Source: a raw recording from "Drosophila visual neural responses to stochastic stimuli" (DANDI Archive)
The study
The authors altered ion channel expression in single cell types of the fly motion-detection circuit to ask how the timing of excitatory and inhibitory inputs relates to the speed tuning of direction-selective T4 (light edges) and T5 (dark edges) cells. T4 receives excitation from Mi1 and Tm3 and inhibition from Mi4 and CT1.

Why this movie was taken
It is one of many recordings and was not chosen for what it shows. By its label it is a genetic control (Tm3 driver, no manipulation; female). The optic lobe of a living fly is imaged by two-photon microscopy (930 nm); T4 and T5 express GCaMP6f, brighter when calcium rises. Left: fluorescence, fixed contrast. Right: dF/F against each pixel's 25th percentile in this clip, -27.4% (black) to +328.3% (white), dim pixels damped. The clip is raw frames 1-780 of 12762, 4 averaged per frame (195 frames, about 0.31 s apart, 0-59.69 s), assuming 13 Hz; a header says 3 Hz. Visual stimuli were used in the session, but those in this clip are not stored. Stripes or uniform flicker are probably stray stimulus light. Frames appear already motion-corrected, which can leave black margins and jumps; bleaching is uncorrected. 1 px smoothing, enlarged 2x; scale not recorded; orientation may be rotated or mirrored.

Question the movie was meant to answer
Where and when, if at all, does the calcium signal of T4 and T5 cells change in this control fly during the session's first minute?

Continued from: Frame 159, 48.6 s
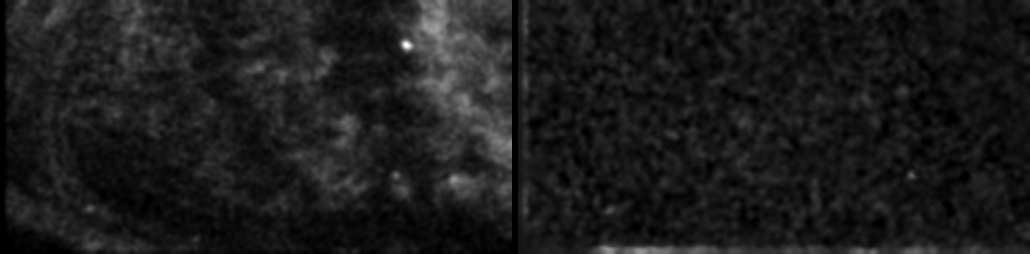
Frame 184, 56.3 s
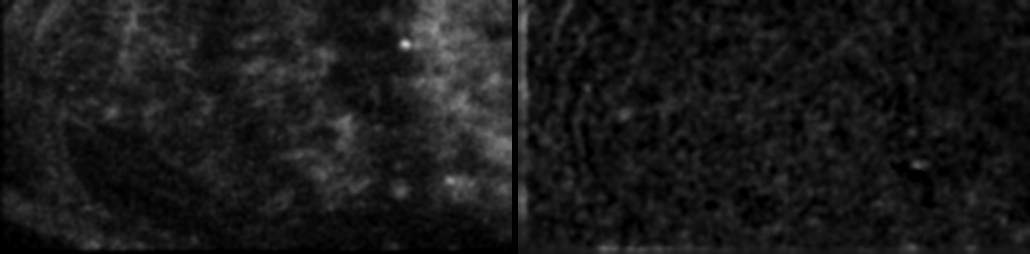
The T4/T5 population stays near resting calcium through 56.3 s, so the quiet period since 41.2 s now spans about fifteen seconds. No arbor or dense-band patch lights up as in the earlier bursts, and resting GCaMP6f fluorescence remains in both. The stray stimulus light reaches its low level at about 50 s and stays there, so these cells probably have little to respond to. Silence in this fly says nothing about the cells' tuning.

The small changes look mostly mechanical. The bright punctum loses roughly a quarter of its fluorescence abruptly at about 50.5 s and stays dim to the end of the interval, without moving sideways. The rest of the neuropil keeps its structure, so this was at most a small depth change, or a change in that punctum alone. The bead beside the lower band is briefly clearer at 49.8 s, then loses its fluorescence by 53.8 s, leaving a thin bright edge against a dark patch in dF/F. This further weakens the idea of calcium loading there. A faint spot near the opposite tissue margin, visible on and off from about 50.2 s to 56.3 s, matches a small punctum in fluorescence, but could be either slight calcium entry or a process entering focus.

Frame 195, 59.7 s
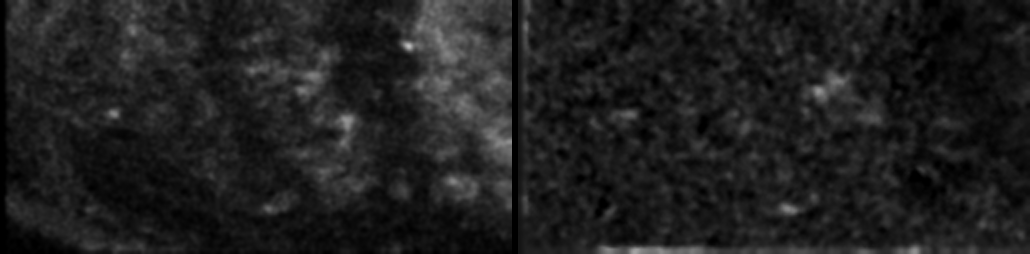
The T4/T5 population stays near resting calcium until about 59.1 s, after which a few separate processes brighten. At 59.4 s the small process at the lower tissue margin lights up, to about twice its resting fluorescence. It is the same place that led the burst at 11.1 s and flickered at 35.1 s. These events are about 24 s apart and fall at the same stage of the stray light's 24 s cycle, which is climbing again from about 57 s. The process is therefore probably driven by the stimulus. By 59.7 s adjoining patches in the strip facing the dense band rise as well. The bright punctum, already dim since about 50.5 s, does not dim further in these frames, so a depth change is not needed. The clip ends before a sweep or decay can be tested.

Over the minute, the strongest case for calcium entry is the burst near 11–13 s, which crossed both neuropil strips in one direction as the stimulus light rose, and which other control flies share. The slower rises do not repeat with the light, and are probably driven otherwise or helped by drift. The dense band, probably cell bodies, mostly stayed near rest. The stimulus itself is not recorded, so its form remains inference.

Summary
T4 and T5 compare differently timed excitatory and inhibitory inputs. In other work, preferred motion depolarises them, admitting calcium that brightens GCaMP6f. Here two strips, probably lobula plate neuropil, lie beside a dense band that is probably T4/T5 cell bodies. Most of the population stayed near rest. Processes beside the lower dense band rose from about 0.6 s, a second group followed from 2.2–3.1 s, and both faded by about 11 s. From 11.1 to 13.2 s terminals in both strips loaded quickly and strongly, one after another, starting near the lower tissue margin; the front crossed a little under half of the imaged height in about 1.5 s, and a first cluster saturated the dF/F scale. The rise of stray stimulus light framed this burst. Small, slow rises followed: a varicosity at 18.5–29 s, a far-strip patch at 23–34 s, and a varicosity with rounded, soma-like structures at about 28–42 s. The population was mostly quiet from 41 to 59 s, until a few processes brightened in the last two frames. Some slow focal drift occurred, from about 26 s and at 50.5 s.

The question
The movie answers this largely. Calcium rose most convincingly in the two strips at 11.1–13.2 s: fluorescence and dF/F rose together, resting structure was unchanged, and both strips advanced in step. Stray light, seen even outside the tissue, rises and falls with a period of about 24 s. Two other flies of this genotype have the same cycle, and show a sweep in the same direction at about the same stage. The burst was therefore very probably a retinotopic response to a moving edge, probably a bright one. Those flies also swept at about 22–25, 33–36.5 and 46–48.5 s; this fly showed no clear sweep then, only a brief, weak flicker at 35.1 s and the start of a response at 59.4 s. The slow rises at 0.6–10 s and 18–42 s do not repeat with the light, so they are probably not edge responses. T4 cannot be told from T5 directly, nor lobula plate layers identified. Without the stimulus record or a manipulated fly, the movie cannot show speed tuning or any effect of genotype.

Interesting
First, two separate strips carried the same wave in step. They may be different direction layers sharing one retinotopic map, which would be odd for a single direction of motion, or layers both tuned to it. I am confident in the travel and unsure of the layers. Edges in four directions, with layer markers, would test this.

Second, several processes and probable cell bodies stayed raised for about ten seconds, far longer than GCaMP6f decay, and out of step with the light. Spontaneous or repeated input could cause this, as could focal drift; confidence is moderate. Repeating it in darkness, with a calcium-independent red marker and a voltage indicator, would separate these.

Third, a small process near the lower tissue margin brightened at 11.1–11.4, 35.1 and 59.4 s, matching the light cycle, yet only the first event was followed by a full sweep within the clip. Other flies' sweeps reverse on alternate brightenings, so direction selectivity may explain the weak response at 35.1 s; confidence is moderate. The remaining raw frames, aligned to the stray light, could show whether full sweeps recur every second cycle.

